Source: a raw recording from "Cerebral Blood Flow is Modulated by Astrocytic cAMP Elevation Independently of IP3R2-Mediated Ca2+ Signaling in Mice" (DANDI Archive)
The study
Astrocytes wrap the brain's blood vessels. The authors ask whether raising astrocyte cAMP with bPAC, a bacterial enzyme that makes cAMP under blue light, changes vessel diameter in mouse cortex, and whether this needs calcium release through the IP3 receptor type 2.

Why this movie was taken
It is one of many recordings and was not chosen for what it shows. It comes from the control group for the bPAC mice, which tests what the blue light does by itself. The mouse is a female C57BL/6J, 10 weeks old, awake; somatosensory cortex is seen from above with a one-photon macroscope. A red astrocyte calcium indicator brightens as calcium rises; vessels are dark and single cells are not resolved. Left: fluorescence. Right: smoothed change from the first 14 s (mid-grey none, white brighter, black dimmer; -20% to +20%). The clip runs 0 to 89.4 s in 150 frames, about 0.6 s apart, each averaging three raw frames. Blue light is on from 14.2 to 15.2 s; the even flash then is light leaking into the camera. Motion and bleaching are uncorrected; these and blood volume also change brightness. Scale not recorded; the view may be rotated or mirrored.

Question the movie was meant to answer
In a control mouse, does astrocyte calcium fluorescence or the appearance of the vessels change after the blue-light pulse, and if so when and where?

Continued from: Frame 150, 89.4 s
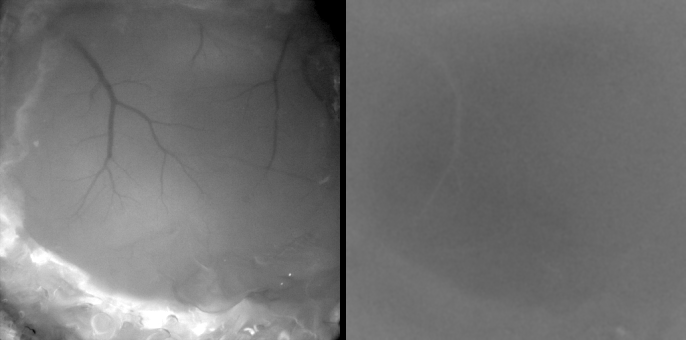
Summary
Astrocytes and blood vessels share this signal: astrocyte calcium brightens the cortex, while blood absorbs light and dims it. The cortex was already active before the blue pulse. It brightened from about 4.5 s, peaked near 7.8 s at almost 10% beside the lower main trunk, and by 13.8 s was back at its starting level, about 4% below the 14 s average that the event itself had raised. The pulse at 14.2 to 15.2 s added leaked light, and the cortex was at the same level again by 15.6 s. Similar large brightenings peaked at 39.0 and 69.0 s, each followed by a return to rest, with smaller swings between. In each event the vessels paled as the tissue rose and darkened as it peaked and fell. Both large vessel trees took part by similar shares, up to about 15 to 19%, without widening. Small brain shifts near 35, 60 and 66 s suggest that the mouse moved as brightenings began. Arousal or movement probably raised astrocyte calcium and changed blood content together; their shares cannot be separated. Slow bleaching or drift added a little dimming.

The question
The movie answers this partly. Fluorescence and vessel contrast both change after the pulse, but no change can be tied to the light. The cortex at 15.6 s is within about 1% of 13.8 s, apart from a faint pale trunk, and stays near that level to 24.0 s, with only a 3% swing by 27.0 s. The later brightenings, at 36.0 to 41.4 s and 67.2 to 71.4 s, are strongest beside the lower trunk and resemble the one at 6.0 to 10.2 s, before the pulse. Vessels turn pale and dark repeatedly, but none widens measurably. Frames at 14.4 to 15.0 s cannot be judged because of leaked light. Another awake recording of this mouse shows similar large swings before and after its pulse, whereas one under ketamine-xylazine, with a much shorter pulse, shows only slow drift. In one bPAC mouse the cortical signal rises by about 50% within 2 s of the pulse; a response of that size would have been obvious here. A small or slow effect could still hide within these swings.

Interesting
1. Three large events peak 30 to 31 s apart, beside the same stretch of trunk. This could be slow arousal acting on a responsive astrocyte region. I am confident they recur, but a rhythm is doubtful: the other awake recording of this mouse has peaks near 11, 28, 51, 72 and 83 s. Blood alone can imitate such signals (PMC12119086). Pupil and movement tracking, a noradrenaline sensor and a calcium-insensitive fluorophore would test the source.

2. Vessel contrast trails tissue brightness by about 1 to 2 s, and is greatest about 3 s after the signs of movement. That matches the haemoglobin peak in pial vessels after running begins (PMC11931294), so blood filling the vessels may help to end each brightening. Confidence is moderate, because brighter tissue also sharpens a vessel's shadow. Haemoglobin reflectance imaging would separate the two.

3. Vessel darkness changes by 15 to 19% between its pale and dark states with no increase in width, in both large trees. A 10% dilation would be expected to widen the trunk's shadow by roughly 3 to 7%, so changed blood content or oxygenation may matter more than diameter. Confidence is moderate, since blur can hide small dilations. Two-photon diameter measurements with a plasma dye would decide.

